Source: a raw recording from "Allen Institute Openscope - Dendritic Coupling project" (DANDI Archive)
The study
Awake head-fixed mice with GCaMP6f in layer 2/3 or layer 5 pyramidal neurons watch a screen, free to run on a wheel. After habituation to Gabor-patch sequences and natural movies, later sessions violate the learned patterns. The project asks whether coupling between apical dendrites and somata depends on how well visual input matches predictions.

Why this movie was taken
It is one excerpt of many sessions, not chosen for what it shows. Male mouse 690226 (Cux2-CreERT2;Camk2a-tTA;Ai93, 164 days old), lateromedial visual area, layer 2/3 pyramidal neurons; brightening reports calcium rises with activity. Two simultaneous two-photon planes: left, nominal 25 µm, aimed at apical dendrites (may include upper somata); right, nominal 160 µm, aimed at cell bodies. A bright cell can ghost at the same spot in the other panel. Gabor sequences (four 0.3 s images, 0.3 s blank, repeating every 1.5 s) run throughout; surprise sequences at 7.9-12.1, 31.9-36.1 and 48.4-50.1 s. Mean running speed is listed as 0 throughout. 160 frames over 50.11 s; 3 raw frames (9.5 Hz) averaged per frame, about 0.31 s, so single Gabor images are barely resolved. Motion-corrected and denoised by the authors; contrast fixed separately per panel, gamma 0.7. Scale not recorded.

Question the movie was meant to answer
Which structures in each plane change brightness, when, and is there any relation to regular or surprise sequences or between planes?

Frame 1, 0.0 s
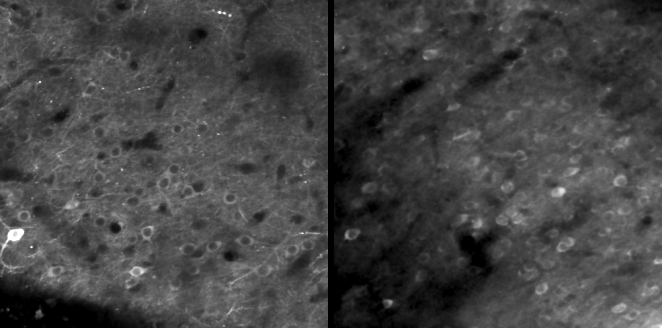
Layer 2/3 pyramidal neurons of a higher visual area, the lateromedial area, are being filmed while a stationary mouse watches a repeating Gabor sequence. Their somata integrate basal input, much of it visual drive, while apical dendrites rising into layer 1 also collect feedback from other areas. Spikes or dendritic events open calcium channels, and calcium binding brightens GCaMP6f. The experiment asks whether a violated sequence changes activity in the two compartments or their coupling.

The shallow plane is not purely dendritic: among fine neurites and beaded processes lie many ring-shaped somata, so it probably reaches upper layer 2, and a brightening there cannot be assumed to be apical. The rings arise because the indicator fills cytoplasm but is largely excluded from nuclei. The deeper plane holds somata between unlabelled blood vessels, blurred by scattering.

Most neurons are dim rings, consistent with sparse firing. One shallow soma with a curving process is intensely bright and looks filled, as does a deep soma beside a dimmer neighbour. A single frame cannot separate current activity from strong expression or indicator in the nucleus; only later dimming would show activity. The regular sequence is running, with the first surprise 7.9 s away.

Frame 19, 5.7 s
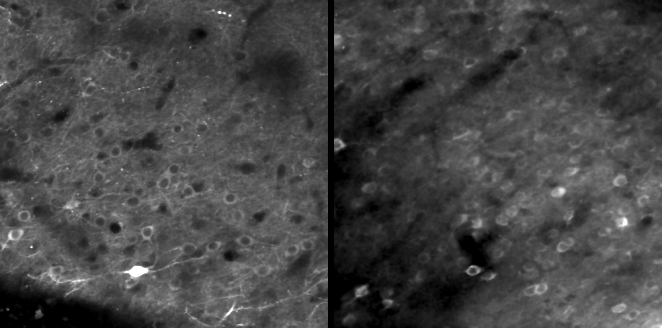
Individual layer 2/3 neurons take turns firing while most stay near baseline, so the predictable sequence is accompanied by sparse activity. The shallow soma with the curving process dims by 0.9 s, brightens again at 1.3-1.6 s and is a ring by about 3 s, showing that its initial brightness was largely calcium, renewed by further spikes. Deep somata also come and go: one near the corner glows at 1.9-2.8 s, another beside the vessel at 2.8 s. The deep filled soma hardly changes, favouring strong expression or nuclear indicator.

The strongest shallow event is dendritic. A thick branched tree, faintly raised at 1.6 s, jumps to saturation between 4.4 and 5.0 s and is fading by 5.7 s. No deep soma visibly rises with it; only a short deep streak at its branch point does, probably a ghost, so its soma may lie outside both planes. A second shallow soma saturates by 5.4 s as the tree fades, with processes lit on both sides at 5.7 s, probably through spikes invading its dendrites. Elsewhere, a long dendrite lights alone at 0.9 s, its soma unidentified.

Each flaring shallow soma has a deep ring at the matching spot that follows it, probably a ghost rather than coupling. No common rhythm is evident, and no surprise has occurred.

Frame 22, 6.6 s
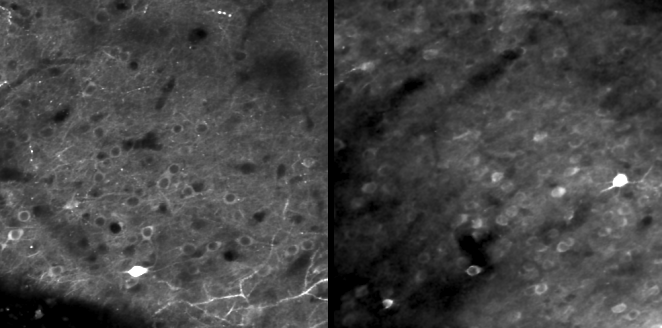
A deep layer 2/3 neuron fires strongly, probably in a burst: its soma jumps from a modest ring to saturated between 6.3 and 6.6 s, with thin processes lighting on both sides. A slight rise and one visible process at 6.3 s suggest the event had just begun. Other deep somata peak at different moments; one flashes at 6.0 s and fades by 6.6 s.

In the shallow plane, activity passes from one dendrite to another. As the thick branched tree continues to fade, a second tree with thinner, differently placed branches lights at 6.0 s, peaks at 6.3 s and is still bright at 6.6 s. Because the two occupy the same neighbourhood but peak more than a second apart, they probably belong to different cells. Back-propagating spikes or a dendritic calcium event could recruit the second; its soma is not identifiable. It leads the deep soma's flare, giving no evidence that they belong to one cell.

The flaring shallow soma stays bright while its processes fade, probably because thin dendrites clear calcium faster and display saturation masks somatic decline. All this happens before any surprise, so the regular sequence alone accompanies strong, asynchronous activity.

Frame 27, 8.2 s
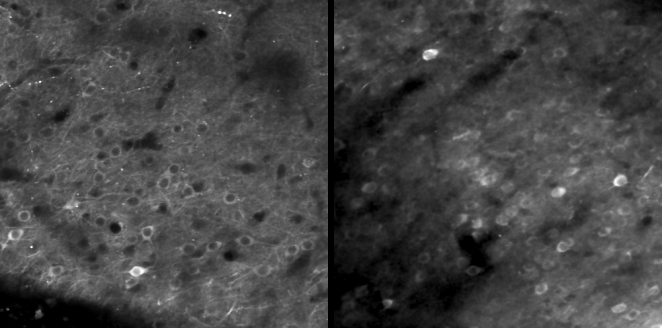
The neurons that fired before the surprise are now clearing their calcium. The shallow branching dendrite drops sharply by 6.9 s and has largely faded by 7.2 s. The deep neuron loses most of its process signal by 7.6 s, while its soma recovers later, showing a dark nucleus again from 7.9 s. Thin processes have more membrane per volume, which probably speeds extrusion, though saturation hides the soma's early decline. The shallow soma that saturated at 5.4 s also returns toward a ring, and its matching deep ring dims too, supporting a ghost.

As the surprise block begins, another deep soma switches on, from near background at 7.6 s to clearly raised at 7.9 s and brighter at 8.2 s, without an obvious shallow partner. Its onset nearly coincides with the block's start, too close at this sampling to call it a surprise response. A small deep somata-neuropil patch brightens at 8.2 s, but another did so at 7.6 s, before the surprise. No population-wide change has appeared.

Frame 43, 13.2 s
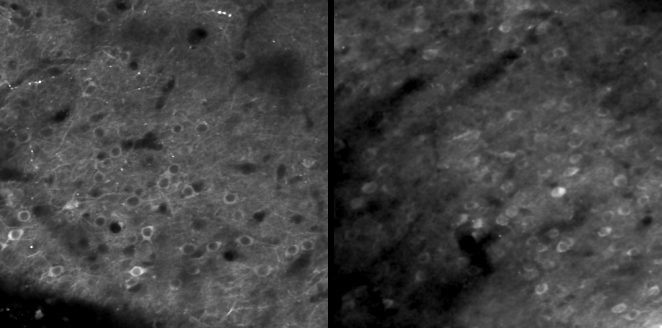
Several deep layer 2/3 neurons fire strongly but at different times during the surprise block. A soma to the right of the vessel saturates at 8.8 s, and two near the corner at 9.1 s. The first has largely recovered by 9.8 s, while the corner pair remains saturated, probably through longer or repeated spiking, and dims later. The soma that switched on at the block's start flares again at 9.5 s; others peak at 9.8 and 10.7 s, and a different neighbour of the latter is raised at 11.7 s, so membership of the active group changes.

In the shallow plane, the long dendrite first seen at 0.9 s lights again at 9.1 s, more strongly, and has almost faded by 9.8 s, when separate short segments flare elsewhere. The soma right of the vessel saturates one frame before it, but stayed dim at 0.9 s, so that coincidence does not identify the dendrite's cell. The thick branched tree that saturated at 5.0 s also lights again at 11.0-11.3 s, less strongly.

By 13.2 s, after regular sequences resume, most transients have cleared. This fits surprise-related recruitment, but strong asynchronous firing also preceded the block, and both dendrites had been active then, so one block cannot establish it. The filled deep soma stays bright throughout, strengthening the expression or nuclear-indicator explanation.

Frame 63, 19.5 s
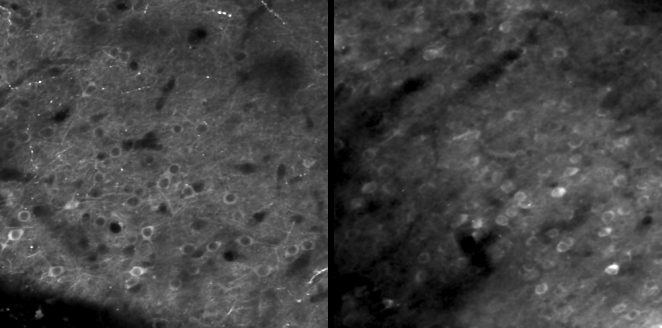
Layer 2/3 neurons keep firing strongly in turn under the regular sequence, which weakens the surprise-related recruitment suggested earlier. Two deep somata near saturation at 14.2 s differ in persistence. One has largely recovered by 15.4 s, while the other brightens again to fill at 16.4 s and is mostly ring-like by 19.5 s. Renewed spiking probably sustains the second, since simple calcium clearance would not produce a later rise. Other deep cells peak at 15.4, 17.3 and 18.6 s, including a neighbouring pair and a soma with a process, and another soma lights at 19.5 s.

In the shallow plane, a short process flares at 17.3 s, a different one at 18.6 s, and a branched one at 19.5 s. Several beaded strands also brighten by 19.5 s. Their regularly spaced swellings suggest axonal boutons, so some shallow signals may be axonal rather than apical-dendritic. The branched process and the new deep soma are active together, but they do not overlie each other and no continuity links them.

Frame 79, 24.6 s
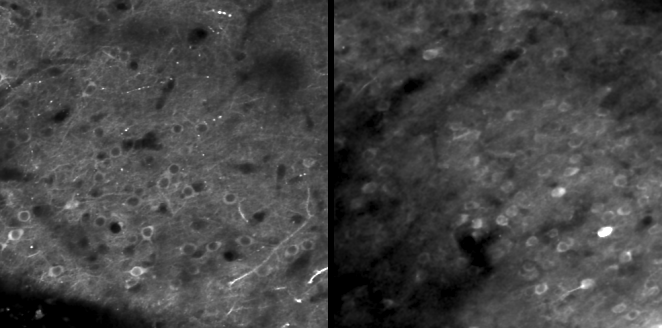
Layer 2/3 neurons continue to fire in turn under the regular sequence, even between close neighbours. Beside the deep vessel one soma peaks at 20.8-21.1 s and the cell next to it at 21.7-22.1 s; elsewhere a ring-shaped soma flares at 23.0 s and is near baseline by 23.6 s. Such staggered peaks favour separate inputs or spiking histories over one shared drive. The deep soma bright at 19.5 s declines unevenly over about 5 s, with new rises at 21.4 and 23.3 s, so further spikes probably prolong it. Far from these, a deep branching dendrite lights at 23.0 s while the soma beside it stays dim; that soma rises only weakly by 24.0 s, as the dendrite fades.

In the shallow plane the long dendrite seen at 0.9 and 9.1 s lights a third time, rising at 24.0 s and peaking at 24.3-24.6 s. A deep soma roughly beneath it saturates only at 24.6 s, and another, with a process, is still climbing then. Neither was raised at 0.9 s, and only the first was at 9.1 s, so neither is a convincing source. Nearby segments that light at 24.6 s probably belong to another tree. The branched shallow process bright at 19.5 s flares at 22.7 s and saturates at 24.6 s, again without a surprise.

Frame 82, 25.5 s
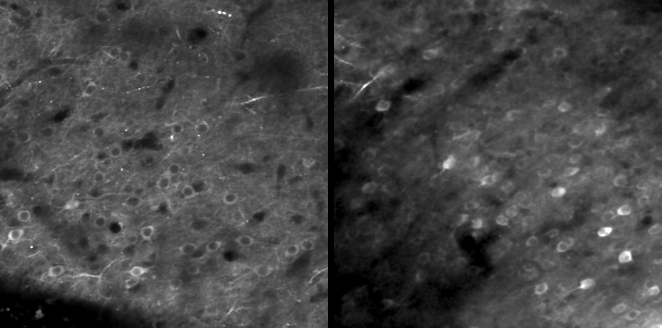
A new set of layer 2/3 neurons takes over as the 24.6 s event ends, again under the regular sequence. The long shallow dendrite falls to about half its peak by 24.9 s, just as the deep soma with the process reaches its own. That soma therefore peaks too late to explain the dendrite, and the soma saturated at 24.6 s, which regains a ring by 25.2 s, had also lagged the dendrite's first rise.

Deep somata then rise in sequence: one flashes at 24.9 s and fades, another climbs from 25.2 s to near saturation at 25.5 s. At 25.5 s a third flares abruptly with a short process. Elsewhere the deep branching dendrite seen at 23.0 s lights again, now together with the soma close beside it. Back-propagating spikes in one cell could do this, but the soma stayed dim when the dendrite lit at 23.0 s, so two separate cells are at least as likely.

Two shallow branched processes, faint at 25.2 s, also strengthen by 25.5 s. Neither has an obvious deep counterpart at the matching spot, arguing against ghosts. This near-synchrony could reflect shared input or chance overlap, but no surprise is needed for it.

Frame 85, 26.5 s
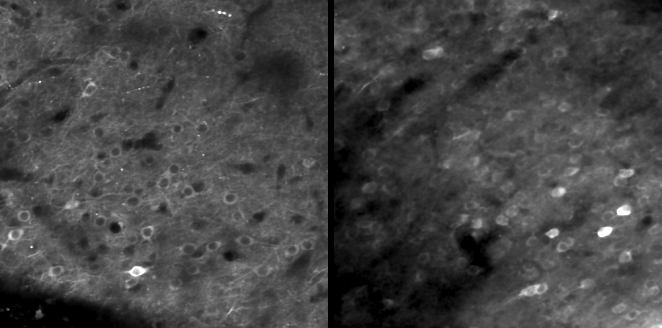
Another handover takes place among layer 2/3 neurons, with no surprise. A deep soma already raised at 25.5 s saturates at 25.8 s with a short process and stays very bright, probably because a burst loads calcium faster than it can be cleared. Its neighbour keeps a dark nucleus until 26.2 s, then looks filled at 26.5 s, so the two cells are not recruited together. Further deep somata rise at 26.2 s, and at 26.5 s one beside an existing ring lights with its process. The three deep somata that flared around 25.5 s fade meanwhile.

The deep branching dendrite and adjacent soma dim together by 26.2 s, but this is weak support for one cell, because they rose separately at 23-24 s. Shallow branches also clear, the lower one largely by 25.8 s. The shallow soma that saturated at 5.4 s climbs only afterwards, near saturation at 26.5 s, so back-propagation from this somatic event cannot explain that branch's earlier signal. Its deep ring brightens only faintly this time.

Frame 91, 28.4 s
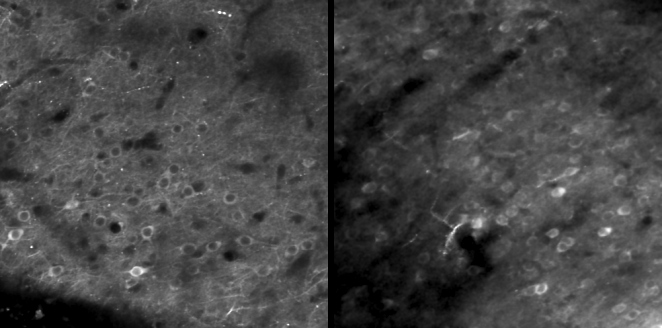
Layer 2/3 dendrites dominate the latest activity, appearing in both planes at different times while the regular sequence runs. In the shallow plane, branched processes light across a wide stretch by 27.1 s, remain bright at 27.4 s and largely fade by 27.7 s. In the deep plane, a branch beside the vessel appears at 27.7 s and strengthens, with more side branches visible by 28.4 s. A neighbouring soma brightens slightly, but neither back-propagating spikes nor a local dendritic event can be assigned. A separate deep process peaks at 27.7-28.0 s, so dendritic recruitment is not tied to one shared event.

The two saturated deep somata clear unequally: one declines steadily to a ring, while its neighbour shows a darker nucleus at 27.1 s, fills again at 27.4 s, then declines, probably after renewed spikes. The adjacent soma peaks around 27.1-27.4 s. The shallow soma also regains its ring as calcium clears.

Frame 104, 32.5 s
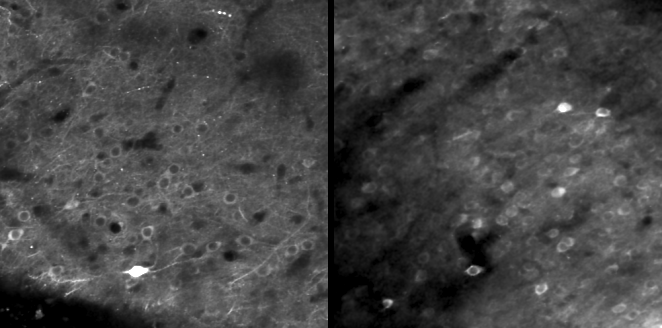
Layer 2/3 dendrites and somata fire repeatedly before the second surprise, and a fresh group of somata becomes active as it begins. A shallow soma flares at 28.7-29.0 s while a branched tree beside it lights. At 31.2 s part of that tree lights again with extra branches, but the soma stays ring-like. At 32.5 s the soma saturates with processes on both sides while most of the tree is dim. The tree therefore probably belongs mainly to another cell, although a local dendritic event is possible. A deep ring beneath this soma brightens with it at 32.5 s, probably a ghost.

The long shallow dendrite active at 24.3 s lights again at 29.3-29.6 s. None of the deep somata that accompanied its earlier events rises, which further weakens their claim to be its source.

Deep somata also flash briefly at 30.3 and 31.2 s, and one near saturation at 31.8 s regains its ring by 32.5 s. Two others without shallow matches are very bright at 32.5 s: one is already strong at 32.1 s, within a frame of the block's start, and the other rises from 32.5 s. Their onset fits a surprise response, but comparable bursts occurred under regular sequences.

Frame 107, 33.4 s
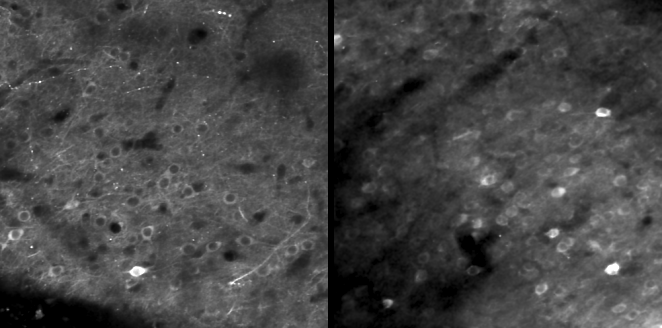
During the surprise block, layer 2/3 neurons fire in relay rather than together. Of the two deep somata bright at 32.5 s, one is already fading at 32.8 s, just as the other saturates and lights two processes, probably through back-propagating spikes. One process points toward the fading cell, but their opposite time courses argue against a single shared event. By 33.4 s the second soma regains a darker nucleus. Three other deep somata then rise from 33.1 s, one reaching saturation at 33.4 s.

In the shallow plane, a long dendrite jumps at 32.8 s and fades thereafter. It peaks before the deep soma roughly beneath it saturates, so that later firing cannot explain it. Beaded, probably axonal, strands brighten by 33.1 s.

The shallow soma loses its process signal first and its deep ring dims with it, strengthening the ghost reading. Different surprise images could recruit different cells, but this staggering resembles regular-sequence activity.

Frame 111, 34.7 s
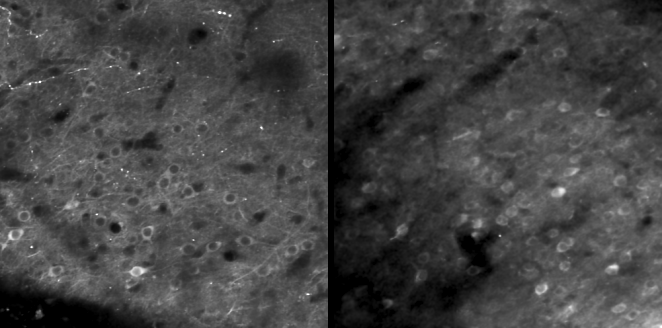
Most of the layer 2/3 neurons that fired early in the surprise block are now clearing calcium, although the block runs until 36.1 s, so it does not hold the local population in sustained activity. The deep soma that saturated with two processes at 32.8 s returns to a ring by 34.0 s. The one that reached saturation at 33.4 s stays so through 33.7 s and is still raised at 34.7 s, probably after a larger or longer burst. Only a few cells replace them. One deep soma, unraised at 33.7 s, lights at 34.0-34.4 s and is fading by 34.7 s, suggesting a short burst; another, left of the vessel, brightens with a short process by 34.7 s.

In the shallow plane, the long dendrite fades to faint traces and the flaring soma regains its ring, while several beaded strands brighten, most clearly by 34.7 s. If these are axons, their signal reports presynaptic calcium entry rather than apical-dendritic activity, and it rises without an obvious matching deep somatic event.

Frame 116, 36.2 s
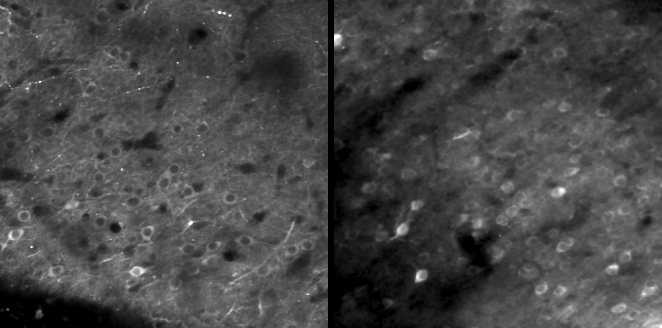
Layer 2/3 neurons fire in a second wave late in the surprise block. A deep soma near the dark tissue margin jumps from a dim ring to near saturation between 35.0 and 35.6 s with one process lit, and keeps about two-thirds of its rise at 36.2 s, suggesting a burst. The soma left of the vessel, dimming at 35.0-35.6 s, brightens again by 35.9 s with a neighbour, probably through new spikes in each. A separate deep process flashes at 35.9 s, the one already seen at 1.3 and 28.0 s.

The long shallow dendrite lights again at 35.3-35.6 s, only 2.5 s after its event at 32.8 s, and halves by 35.9 s. A deep soma roughly beneath it brightens and declines in step this time. Yet at 32.8 s that soma was unraised when the dendrite peaked, and it stayed dim at 0.9, 9.1 and 29.3 s, so this match is probably coincidence and the dendrite's own soma likely lies elsewhere. The two surprise events, with that at 9.1 s, are the dendrite's strongest so far, but it also fires under regular sequences. Different shallow segments light at 36.2 s, as the block ends. The beaded strands dim, so their activity was transient too.

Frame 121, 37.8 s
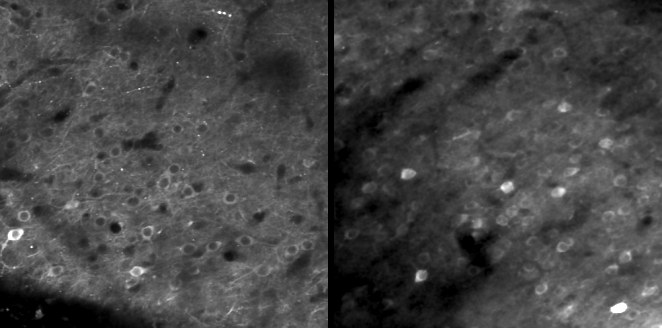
Layer 2/3 neurons keep taking turns as the regular sequence returns, so ending the surprise block does not quiet the deep plane. The pair left of the vessel falls close to baseline by 36.9-37.2 s, while a soma above it climbs from a dim ring at 36.2 s to look filled by 37.2 s, and another above the vessel brightens more gradually. Rises this long probably reflect several spikes, because GCaMP6f responds to a single spike faster. The soma near the tissue margin dims, rises again at 37.2 s, then regains a ring, indicating renewed firing. Another surges to saturation between 37.5 and 37.8 s, probably in a burst.

Shallow dendritic segments instead fade by about 36.9 s and few replace them. This does not show uncoupling, since the active somata's tufts may lie outside the plane. One shallow soma flares with a curving process by 37.8 s, and a faint deep ring at the matching spot is probably its ghost.

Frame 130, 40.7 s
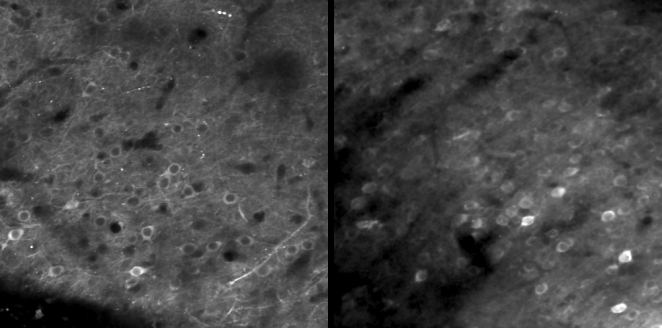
Layer 2/3 neurons continue their relay under the regular sequence, and the newest event lights the long dendrite again. Most somata active at 37.8 s decline over a second or so, and the flaring shallow soma loses its process by 38.4 s, but the corner soma stays near saturation until about 40.3 s. It dips at 38.8 s and refills at 39.4 s, so renewed spikes probably sustain it. Two other deep somata rise at 38.4 s and brighten at 38.8 s; one fades quickly, then rises again at 40.7 s, while the other stays bright through 39.7 s, probably after a longer burst.

At 39.7 s another deep soma lights with a long thin process, probably through back-propagating spikes, and both are largely cleared by 40.3 s. Its close neighbour, unraised then, saturates by 41 s, so adjacent cells again fire separately. The shallow branched tree seen at 29.0 s lights at 39.7-40.0 s and fades.

The long dendrite begins to rise at 40.3 s and peaks at 40.7 s, when a deep soma roughly beneath it flares. This order could suggest dendritic activity leading somatic firing, but that soma stayed dim when the same dendrite lit at 9.1, 29.3 and 32.8 s, so they are probably different cells.

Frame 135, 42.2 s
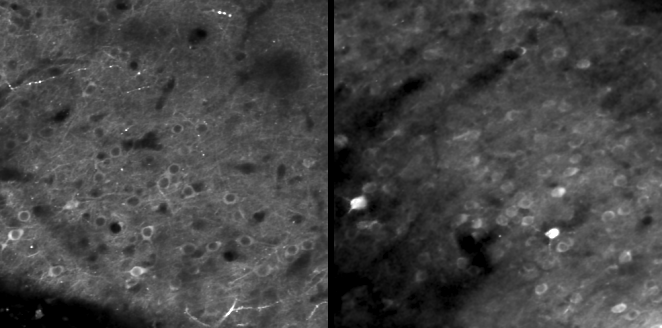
Layer 2/3 activity passes to new cells under the regular sequence, and the thick branched shallow tree fires its strongest event so far. The long dendrite nearly vanishes by 41.0-41.3 s while the soma roughly beneath it dims more slowly, as expected if thin processes clear calcium faster, though this does not link them.

The tree is the one active at 5.0 and 11.0 s. Apart from a short stretch near one tip at 41.0 s, it stays dark until it lights along its whole visible length at 41.3 s, peaks at 41.6 s and has fallen to about a third by 42.2 s, suggesting a brief spike burst or dendritic calcium event. No deep soma visibly rises beneath it, so its soma may lie outside both planes. A short deep streak at its branch point appears with it, as at 5.0 s, which makes a ghost likely.

A long beaded strand, probably axonal, brightens from 41.3 s and persists. Two deep somata peak at 41.0 s and then decline. Another near the dark left margin climbs from 41.3 s to saturation, whereas one beside the central vessel surges only between 41.9 and 42.2 s, with fine processes lit, so their recruitment is staggered.

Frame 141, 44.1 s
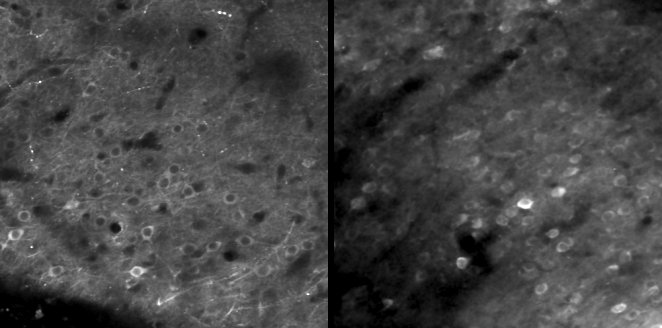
Layer 2/3 neurons continue their staggered activity under the regular sequence, with individual cells differing in how long they fire. As the two saturated deep somata clear, one above the central vessel rises from 42.5 s and is bright by 42.9 s, then brightens further to a peak at 43.8 s, probably because new spikes add calcium. Its nucleus stays darker throughout, so this rise lies mainly in the cytoplasm. A soma beside the vessel, barely raised at 43.2 s, jumps by 43.5 s and is dimming at 44.1 s, suggesting a shorter burst. Two others peak near 43.2 s and fade at different rates.

The thick shallow dendrite loses its side branches first, largely by 42.9 s, and its main segment later, consistent with faster clearance in thin processes. At 44.1 s different shallow processes light nearby, one already visible at 43.8 s, without a deep soma clearly tied to them. The long beaded strand fades while shorter beaded segments light elsewhere, so these probable axons also take turns.

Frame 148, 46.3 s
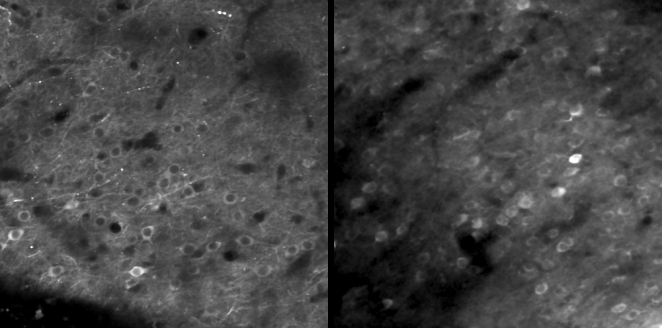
Layer 2/3 neurons hand activity to new cells under the regular sequence, about 2 s before the third surprise. The soma above the central vessel regains a clear ring by 44.8 s, while a pair farther away peaks at 44.4 s and is near baseline by 45.4 s. Another soma, left of the vessel, is raised at 45.4 s and then declines, suggesting a short burst.

One deep cell recruits more gradually: its short process is visible at 45.4 s with the soma slightly raised, and both strengthen to about 46.0 s. Spikes invading the process probably explain this, but their starting point is unresolved. A nearby soma, unchanged at 46.0 s, saturates at 46.3 s, so the two are not synchronous.

The shallow branches lose most of their signal between 44.4 and 44.8 s, just as a separate shallow soma becomes brighter; it stays so through 45.7 s. Long, thin shallow processes light at 46.3 s, without a trunk linking them to the newly active deep soma.

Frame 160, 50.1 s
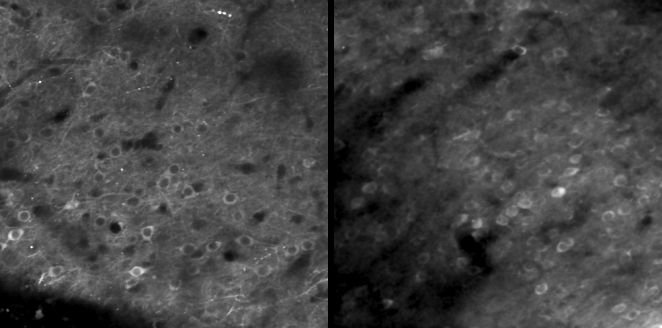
Layer 2/3 neurons are quieter across the deep plane as the third surprise begins, and only a few cells join in afterward. The deep soma that saturated at 46.3 s stays so at 47.0 s, then declines over about 3 s, as expected after a strong burst. The cell with the short process mostly clears by 47.6 s, when another soma flashes briefly.

After surprise onset at 48.4 s, the branched shallow tree seen at 29.0 and 40.0 s lights at 48.8 and 49.5 s, is brightest at 49.8 s and weaker by 50.1 s, without an obvious deep soma rising beneath it. A deep soma at the vessel's end, unraised at 48.8 s, flares at 49.2-49.5 s with a dark nucleus and short processes, then largely clears by 50.1 s, suggesting a short burst. Another deep soma rises more modestly at 49.5-49.8 s. Beaded, probably axonal, segments light last. The long dendrite that flared in both earlier surprise blocks stays dark, though only 1.7 s of this one is seen.

Across three surprise blocks, activity stays sparse and staggered, much as under regular sequences. A small surprise-selective group remains possible, but this excerpt establishes neither surprise responses nor dendrite-soma coupling.

